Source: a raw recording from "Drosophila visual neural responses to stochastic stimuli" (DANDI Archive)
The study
The authors alter ion channel expression in single cell types of the fly's motion-detection circuit and ask how the timing of excitatory and inhibitory inputs affects the speed tuning of the direction-selective T4 (light edges) and T5 (dark edges) neurons.

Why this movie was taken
It is one of many two-photon recordings, made to compare T4/T5 responses in manipulated and control flies. This living female is, by its label, a genetic control: slo overexpression transgene, no target cell type. T4 and T5 in the optic lobe are imaged with GCaMP6f (brighter when calcium rises; 930 nm excitation). Left panel: fluorescence, fixed contrast. Right panel: dF/F against each pixel's 25th percentile in this clip, black -36.4% to white +391.1%, dim pixels damped. The session included sine-wave gratings, but what was shown and when during this clip is not stored. The clip is the first 59.69 s of a longer recording: 195 frames, each averaging 4 raw frames, about 0.31 s apart assuming 13 Hz (the series header says 3 Hz, taken as an error). Stored frames appear motion-corrected, so black margins and jumps can occur; 3 raw frames were moved back. Stripes or uniform flicker are probably stray stimulus light. Smoothed 1 px, enlarged 2x; scale not recorded; orientation may be rotated or mirrored.

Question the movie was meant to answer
Does calcium in T4 and T5 neurons of this control fly change during the clip, and if so when and where?

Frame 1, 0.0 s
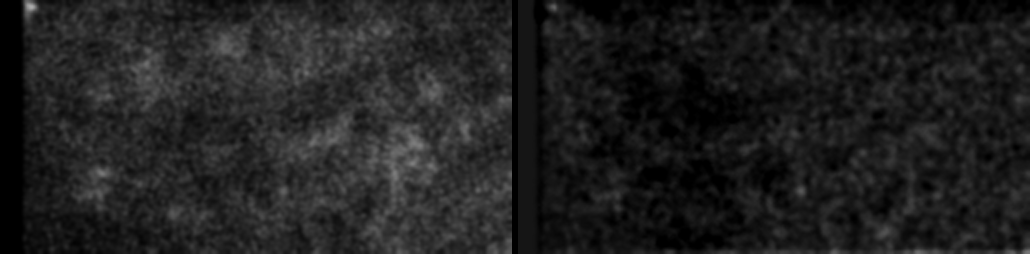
T4 and T5 are the first strongly direction-selective neurons in the fly's ON and OFF motion pathways. From other work, T4 dendrites in the medulla and T5 dendrites in the first lobula layer compare excitatory and inhibitory inputs that arrive from neighbouring points of visual space with different delays. The preferred direction makes the cell depolarise and admit calcium. Both types send axons to the lobula plate, where four layers each carry one direction, so a moving grating should raise GCaMP6f fluorescence in some terminals and spare others. The study shifts input timing by changing channels such as Slo, a calcium-activated potassium channel that helps repolarise neurons. This fly carries the slo transgene without a target cell type, so its circuit should show normal tuning.

At the start the neurons appear to be at rest. The neuropil glows dimly and unevenly, and its few brighter patches probably mark denser processes or higher resting calcium. They hardly stand out in dF/F, so they are not evidence of a response. The close-up tissue sits at or below its own 25th percentile, so its signal is low relative to most of the clip. Individual cells and layers cannot be identified, and nothing here shows whether a stimulus is on.

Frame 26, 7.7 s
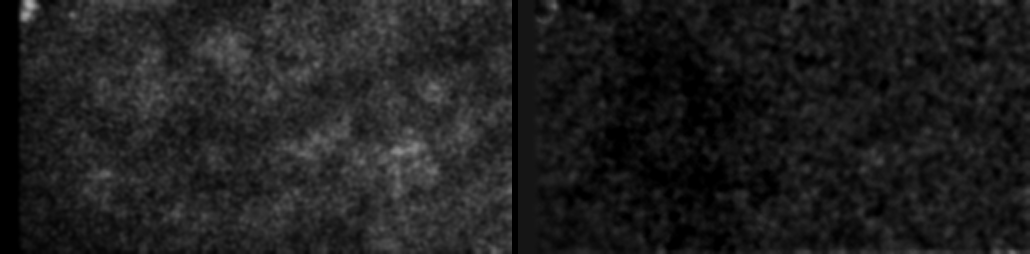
T4 and T5 stay near rest through these eight seconds, with no clear calcium response. The same patches of neuropil remain dimly visible, which fits stable processes with differing GCaMP6f content or resting calcium rather than newly recruited terminals. One small area of neuropil in the close-up looks slightly raised in dF/F at 6.5 and 7.7 s, but it barely exceeds the flicker between frames, so I would not call it a response yet.

A broad region on one side of the neuropil stays below its own 25th percentile throughout, so its fluorescence must be higher for most of the clip. That could mean later activity, but slow tissue drift could do the same.

From other work, T4 and T5 give little calcium signal without motion in their preferred direction, and T4 also receives tonic glutamatergic inhibition in darkness from Mi9. The quiet therefore probably means no effective motion stimulus is reaching these cells, though stimulus timing is unknown.

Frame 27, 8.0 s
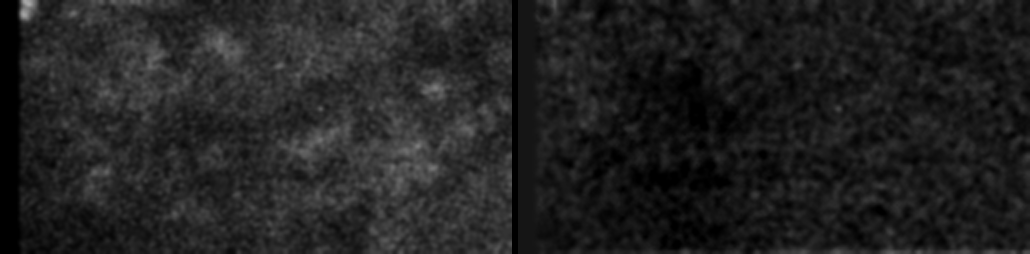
T4 and T5 processes probably begin to respond here, although the change is still small. Over this 0.3 s the part of the neuropil that had been below its own 25th percentile climbs toward it, so the low region shrinks. The gain is largest in two adjoining clumps, which move from about 20% below that level to about 5 to 13% above it. That is several times the flicker between frames in the preceding seconds, while the opposite side gains only a few percent.

The resting patches hold their places and stay as sharp as before, so a shift of the tissue is an unlikely cause. Stray stimulus light would lift all tissue more evenly, so at most it adds to the rise. The simplest reading is that calcium has just started to enter some T4/T5 processes near the end of this averaged frame. GCaMP6f can rise within a few hundred milliseconds, so a real response should grow in the same processes over the next frames; this small step alone cannot prove it.

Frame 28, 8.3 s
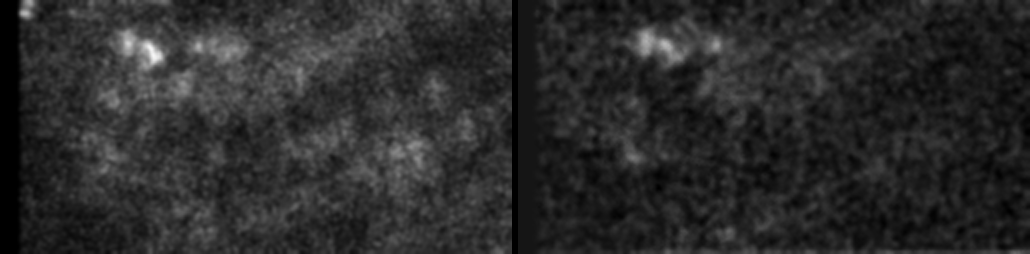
A small group of T4/T5 processes now shows the clip's first convincing calcium rise. Within one 0.3 s frame, two adjoining clumps of neuropil and a third spot nearby brighten sharply, with dF/F reaching roughly 200% or more, far above the earlier flicker. A weaker patch rises farther away, and the surrounding neuropil gains slightly, while most of the opposite side stays near baseline.

Such a patchy rise argues against stray stimulus light, and the other landmarks hold their places, so a sideways shift is unlikely; brief movement in depth remains possible. Probably these neurons were depolarised enough to open voltage-gated calcium channels, as expected when motion in their preferred direction enters their receptive fields. The quiet neighbours may prefer another direction or view another part of space; their layers cannot be identified here. GCaMP6f's speed fits this abrupt onset, but whether the response is sustained is not yet known.

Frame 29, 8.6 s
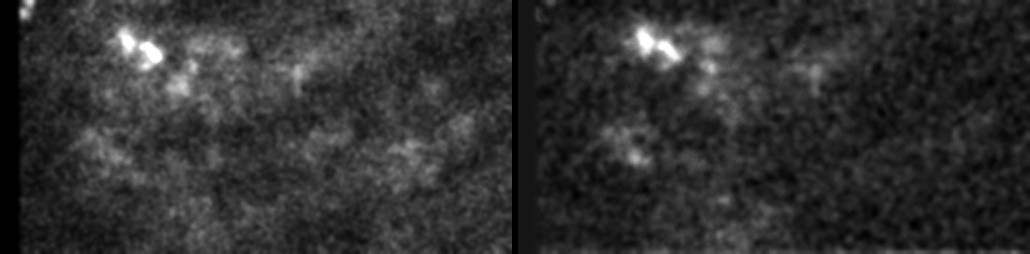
The calcium response strengthens and spreads to more T4/T5 processes. The two adjoining clumps that rose at 8.3 s keep their positions and now reach or exceed the dF/F display limit of about 390%, so their true peak is unknown. This growth in the same processes is what a real response should show, and it suggests calcium entry continued beyond the first frame, although GCaMP6f's own rise time contributes.

Neighbouring processes do not all follow in step. The third spot climbs further, to just under 200%, and the processes next to it brighten toward 150%. The weaker distant patch doubles, from about 40 to 80%, and the neuropil beyond it rises too. A separate small spot appears on the border of the quiet side, reaching well above 100% at its centre, while the rest of that side stays near baseline. Such uneven timing makes a single movement in depth less likely. Because T4/T5 terminals appear to map visual space (PMC5047565), staggered recruitment could reflect motion reaching successive receptive fields, but differing response strengths or thresholds would look similar.

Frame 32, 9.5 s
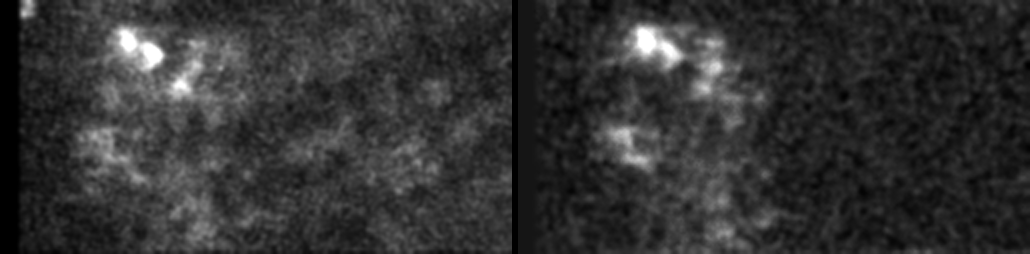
The calcium response is now sustained in one part of the T4/T5 neuropil, while a briefer response elsewhere is ending. The two adjoining clumps remain at or near the dF/F display limit, and the processes beside them strengthen and stay raised, including the third spot. The weaker patch farther away fills in over successive frames, from about 80 to 125%, and a rise of roughly 75% spreads beyond it. By contrast, the small spot on the border of the quiet side peaks at 8.6 s, falls to about a third of that by 9.5 s and leaves only a faint trace.

Because GCaMP6f would begin to decay within this time, the plateau suggests continued calcium entry, probably driven by ongoing motion in these neurons' preferred direction. The brief spot could be an onset response or a passing edge in neurons tuned to another direction. Opposite courses in neighbouring tissue argue against stray light as the main cause; the steady landmarks make movement in depth less likely.

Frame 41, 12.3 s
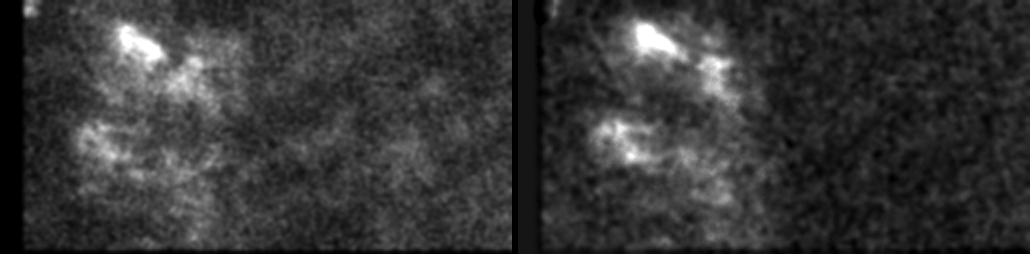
The same T4/T5 processes stay active, and the response has now lasted about four seconds without decay. The two strongest clumps stay at or near the dF/F display limit. The processes beside them and the weaker patch farther away strengthen until about 10 s and then hold, and at 12.0 to 12.3 s the strongest clump and the patch gain again. No new region joins, and the opposite side shows only a slight, even lift.

GCaMP6f normally loses much of its signal within about a second once calcium entry stops, so these neurons are probably still being driven, most simply by continued motion in their preferred direction. A moving grating could also modulate each cell as its bars pass, but averaging, display saturation and population overlap could hide that rhythm.

The clumps blur together at 12.3 s, but they were distinct at 11.7 s, and fine detail softens across the tissue while the margin shifts. This probably reflects slight tissue movement and makes my earlier confidence in steady landmarks too strong for this interval. Blur alone should lower the peaks rather than raise them, so some of the late gain is probably calcium.

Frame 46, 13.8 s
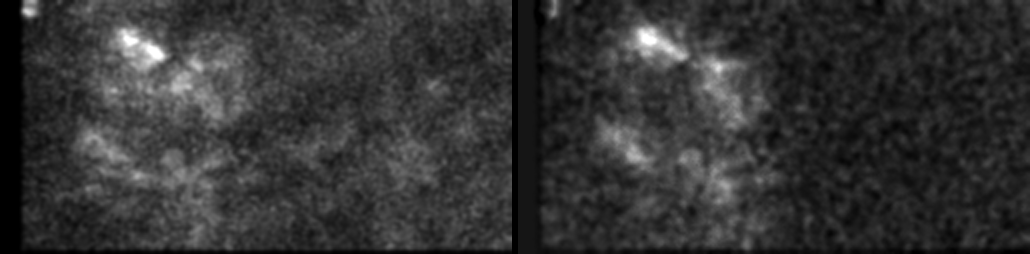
The T4/T5 response passes its peak and starts to wane, after activity shifts briefly toward the quiet side. The strongest clump and the distant patch are highest at 12.3 s. One frame later the processes beside the clumps reach their maximum, near 260%, and the band of processes between them and the quiet side jumps from about 80 to 135% by 12.6 to 12.9 s. All then decline: the strongest clump's saturated core shrinks by 13.8 s, its neighbour drops below the limit, and the distant patch dims to about 120%. The opposite side remains near baseline.

This order, from the far part of the active side toward the quiet side within about half a second, is what an edge crossing neighbouring receptive fields could produce, on top of the sustained response. Slight movement at 12.3 s limits confidence, but the band gains far more than a change in sharpness should give.

Calcium entry has then probably weakened but not necessarily stopped. If it had ended early in this interval, GCaMP6f should have fallen further, although saturation hides the true peak and strongly loaded terminals can clear calcium more slowly. Adaptation or a less effective stimulus could explain the gradual loss.

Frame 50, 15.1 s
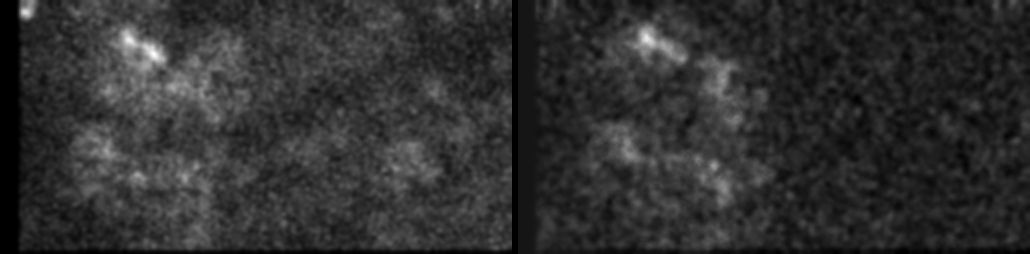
The T4/T5 response keeps waning, and now every active group of processes takes part. The strongest clump holds near the dF/F display limit until 14.5 s, then falls clearly by 15.1 s. Its neighbour also ends weaker, despite a brief gain at 14.8 s that is no larger than the flicker between frames. The processes beside them thin out and dim steadily, and the patch farther away fades after 14.2 s. All remain above baseline, no new group is recruited, and the opposite side stays quiet.

A decline shared by separated processes suggests a common cause, probably the loss or weakening of motion drive, rather than an edge leaving one receptive field. With drive reduced, calcium pumps and buffers would gradually lower calcium. The fall is slow for GCaMP6f after a brief event, but a long, strong response can leave a lingering calcium load. Some residual drive or adaptation would look similar, so the stimulus may not have ended.

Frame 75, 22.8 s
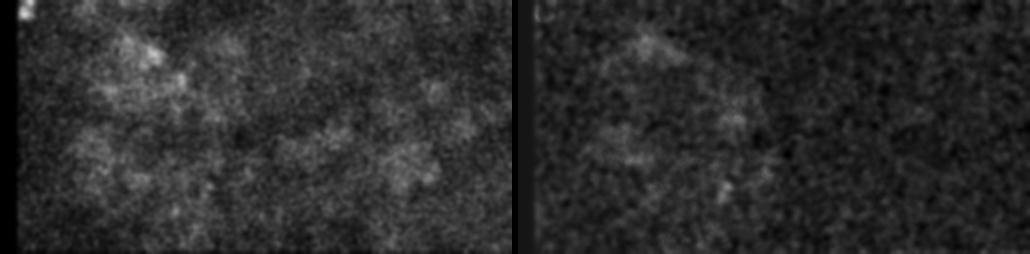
T4 and T5 stop declining for several seconds and then begin to fall again together. By about 16 s the steep loss is over, and calcium settles on a plateau: the strongest clump drifts only from about 170 to 125% by 21.8 s, its neighbour stays near 100%, the patch farther away near 75% and the band toward the quiet side near 60%. The processes beside the clumps fade most. The strongest clump dips at 19.1 s and brightens around 20.3 s, a change of about 30% that its neighbour does not share. From about 22 s every group drops at once, and by 22.8 s the clumps stand near 75 to 95%.

A plateau of six seconds is far too long for GCaMP6f's own decay, and simple clearance should fall steadily rather than level off. Weak continuing input is therefore more likely, for example from a stimulus that is still present but less effective. The shared drop near 22 s fits a loss of that input.

The opposite side and the dim margin are also lifted slightly, by the same amount in bright and dark tissue, which is probably stray stimulus light. That lift is several times smaller than the signal on the active side, so it cannot explain the plateau.

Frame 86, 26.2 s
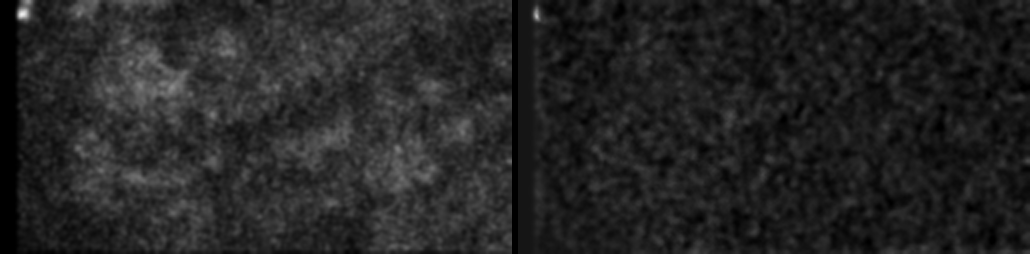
T4 and T5 return close to rest, about 18 seconds after their response began, but a brief wave of calcium crosses the active side first. At 23.7 to 24.0 s a small group of processes at the outer margin, beyond the distant patch, brightens by about 100%. At 24.3 s the activity has moved on, at 24.6 s it reaches the band toward the quiet side, and at 24.9 s it lies at the band's far edge; by 25.2 s it has faded. The resting patches on the quiet side stay sharp and in place, and movement would not light neighbours in sequence.

Because T4/T5 terminals appear to map visual space (PMC5047565), the wave is probably an edge or bar passing across their receptive fields. Five other flies of the study show a brief response at this time, and in four it sweeps in the same direction across the image, which points to the stimulus rather than spontaneous activity.

Meanwhile the two clumps keep sinking, from about 80% at 24.0 s to under 30% at 26.2 s, and no group stands out in dF/F at the end. Pumps and buffers are probably clearing calcium with little input left. The opposite side stays at baseline.

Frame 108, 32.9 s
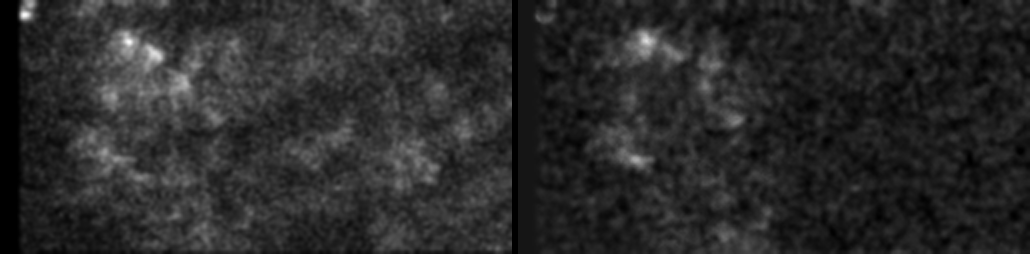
A second calcium response has begun in T4/T5 processes on the previously active side, about 24 s after the first began. These neurons stay at rest through 31.7 s, when the clumps have fallen from the slight residue of 26.2 s to baseline, so calcium was still clearing when I called it near rest. At 32.0 s the distant patch already rises by about 20%, and at 32.3 s it and the two clumps are clearly raised. By 32.9 s several separate groups have brightened over three frames, the strongest to about 300% at its core but below the display limit, and weaker patches rise around and beyond them. The opposite side stays near baseline.

The arrangement of adjoining clumps plus distant patch resembles the first response, so much the same population has probably been driven again, most simply by another stimulus with effective motion. This time the patch leads slightly and the clumps follow, and the rise is slower than at 8.3 s, which a different direction of motion or a weaker drive could explain. The quiet side's resting patches hold their places and sharpness, so a focus shift is an unlikely cause.

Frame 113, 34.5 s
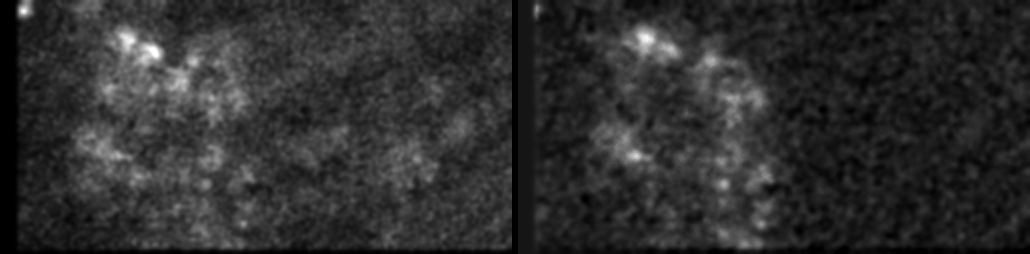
The second calcium response is sustained and now recruits more T4/T5 processes. The two adjoining clumps strengthen by 33.5 s, when the stronger touches the dF/F display limit, and stay bright, and the separate patch farther along the active side holds near 100% through 34.5 s. Calcium entry is probably continuing, since GCaMP6f would otherwise have begun to fall.

Between these clumps and the quiet side, a looser set of processes fills in more slowly. It reaches half its height about 0.3 s after the clumps, and by 34.5 s forms a broken band near 105%, also visible in raw fluorescence. Individual spots fluctuate, and one seen at 32.9 s dips and then returns within a second, so I cannot read an orderly sweep through receptive fields. The band could be terminals sharing a lobula plate layer, with the silent opposite side tuned to another direction, but that is a guess. Later recruitment could reflect weaker drive building up or motion arriving later.

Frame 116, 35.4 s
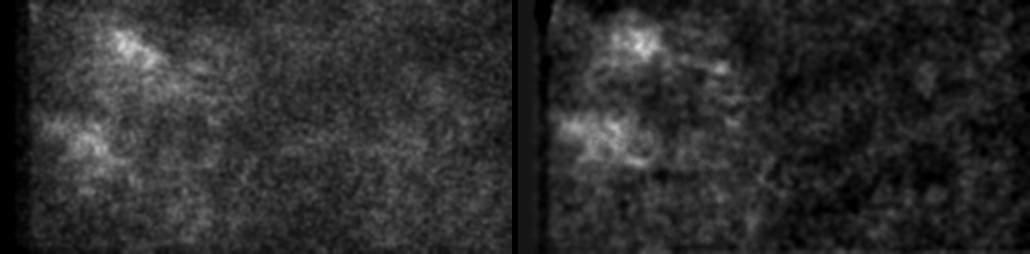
The second T4/T5 response continues, but activity shifts from the band toward the quiet side to the distant patch. The band is highest at 34.5 to 34.8 s, near 105%, and falls to about 75% by 35.1 s. At that moment the adjoining clumps are still strongly raised and the patch farther along the active side jumps from about 100 to 145%, with two bright foci. Both changes come before the tissue visibly moves. Losing drive in one group while a neighbouring group gains it is what an edge crossing successive receptive fields could produce, here moving away from the quiet side, the reverse of the shift at 12.3 to 12.9 s. Faster adaptation of the band is possible but would not explain the patch's gain.

At 35.4 s the tissue almost certainly moves: clumps, patch and band all smear, the margin shifts, and the quiet side's resting patches lose definition too. The patch's apparent spread and the band's near disappearance in that frame therefore cannot be read as calcium changes. Light still concentrated at the clumps and patch suggests that the response itself has not ended.

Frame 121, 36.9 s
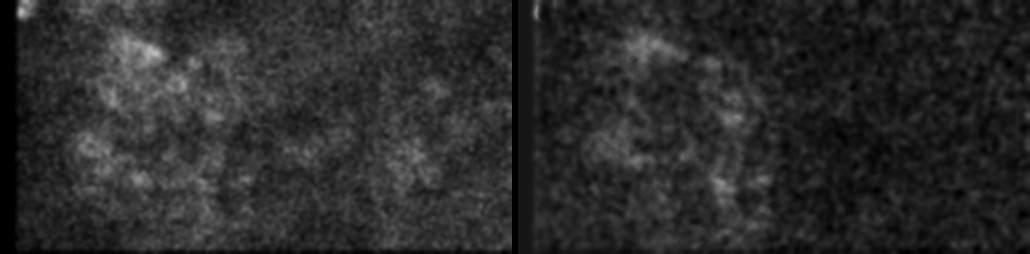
The second T4/T5 response is now waning, fastest in its strongest processes. The tissue still smears at 35.7 s, and definition returns at 36.0 s, so changes between those frames are partly a matter of focus. After that the resting patches on the quiet side stay clear, yet the stronger clump falls from about 150 to 110% and the separate patch farther along from about 110 to 75% by 36.9 s. That decline is therefore probably falling calcium, nearly five seconds after onset, as drive weakens or adapts.

The band is visible again from 36.0 s as a broken chain and holds near 60% through 36.9 s. It does not regain its 34.5 s level of about 105%, so its earlier drop was real, as I suggested at 35.4 s, and not just a change in depth. Having lost its extra drive first, the band now levels off while the other groups are still falling toward it. A weak continuing input or slow clearance could hold it there. The opposite side remains near baseline.

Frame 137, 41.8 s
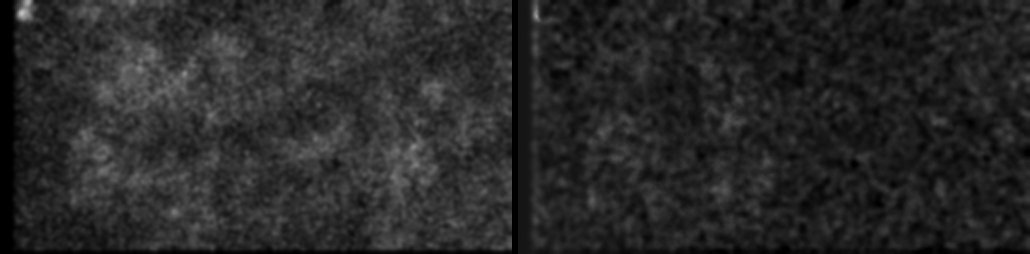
T4 and T5 settle onto a weak residue about ten seconds after their second response began. The two strongest clumps dim from about 100% at 37 s to under 50% by 39.1 s, then level off near 30% and no longer stand out. The broken band toward the quiet side and the patch farther along sink more slowly, to about 30 and 40%, with a few spots in the band still distinct at 40.9 s.

Drive has therefore become weak, leaving pumps and buffers to clear most of the calcium, but the levelling off suggests that a little input persists. Part of the residue is probably stray stimulus light, because the quiet side is lifted evenly by about 10%; the active side is lifted several times more. The steep part of the fall is quicker than after the first response. That response was stronger and longer, so a smaller calcium load this time could explain the difference.

The quiet side's resting patches remain clear at 40.9 s while the clumps no longer stand out, so general defocus cannot explain the loss, although some softening at 41.8 s may exaggerate it. No opposing population has responded.

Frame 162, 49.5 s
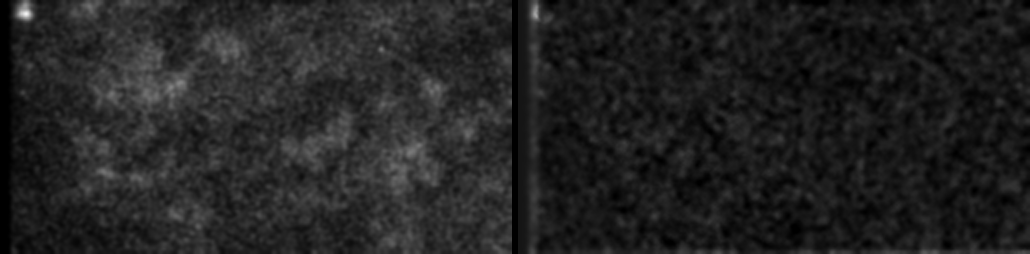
A short calcium wave crosses T4/T5 processes on the active side, this time away from the quiet side. Until 46.2 s the weak residue persists almost unchanged. At 46.5 s the band toward the quiet side brightens faintly, at 46.8 s one compact focus in it exceeds 200%, at 47.1 s a second focus lights up between the band and the distant patch, and at 47.4 s the patch itself rises. By 48.0 s all are back near their starting level. The two clumps that led the earlier sustained responses do not take part. The quiet side's landmarks stay in place, so movement is not the cause.

Each group is raised for only about 0.6 s, which fits a brief calcium entry followed by clearance near GCaMP6f's own pace. The sequence is probably an edge or bar passing over neighbouring receptive fields, in the opposite direction to the wave at 23.7 to 24.9 s. Five other flies of the study show a similar brief response at about the same time, so spontaneous input is unlikely.

Afterwards the residue drains away in every group, and by 49.5 s most of these neurons are within about 10% of baseline. A faint thin process on the quiet side at 49.5 s is probably a slight depth change.

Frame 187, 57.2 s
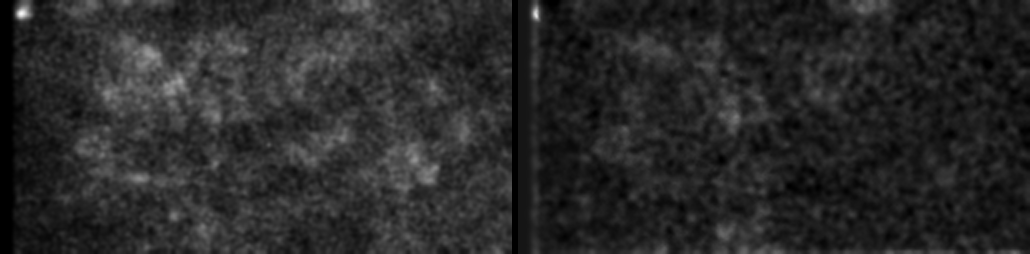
T4 and T5 rest for about seven more seconds, then a new rise begins in processes on the previously active side. Through 56.6 s that tissue stays at or just below baseline, so the last calcium residue has cleared. At 56.9 s the first signals are a spot in the band and a separate spot on the border of the quiet side, each near 90% at its centre. By 57.2 s several patches on the active side brighten together, the strongest to roughly 100% or a little more, while the border spot already weakens.

This is probably a third sustained response beginning, as just-arriving motion drive could produce. The border spot behaves like the one at 8.6 s, so some neurons there seem to answer only the onset. Raw fluorescence gains in the same area, and the quiet side's landmarks keep their places and sharpness, which favours calcium over a depth change.

A patch at the tissue edge, toward the quiet side, has been raised since about 51 s and more strongly since 53.2 s, when no other tissue was active, so slow drift into view is likely. At 57.2 s it jumps with the others, as it did at 32.3 s, so it may also hold a brief onset response.

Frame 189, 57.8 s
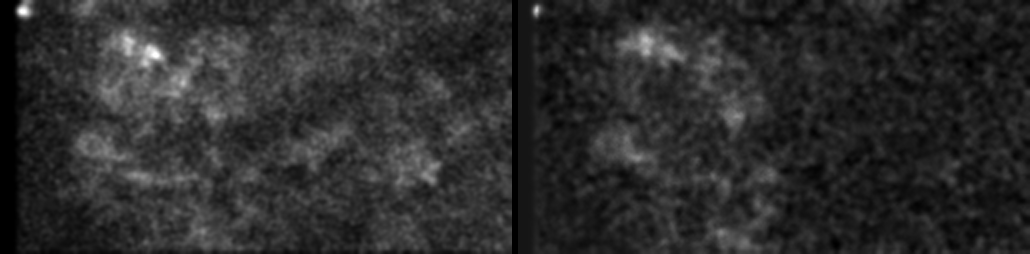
The new calcium rise is now clearly real, because the same T4/T5 processes keep brightening over successive frames. Both adjoining clumps gain at 57.5 s, and by 57.8 s they stand out, the stronger exceeding 200% in dF/F at its core. The separate patch farther along the active side fills in too, to about 75%. The quiet side's resting patches stay visible at near-baseline dF/F, so a depth change is an unlikely explanation.

A spot between the clumps and the quiet side, part of the earlier band, was already among the brightest at 57.2 s and gains less afterwards. This part of the band reaches half its height about half a second before the strongest clump. In the second response the band filled in after the clumps, so recruitment order is not fixed. A different direction of motion or starting phase could explain that, as neighbouring receptive fields would then be reached in another order.

The patch at the tissue edge fades quickly as the sustained groups rise. It shares their onset but not their course, so it is either a brief onset response, tissue drift or both.

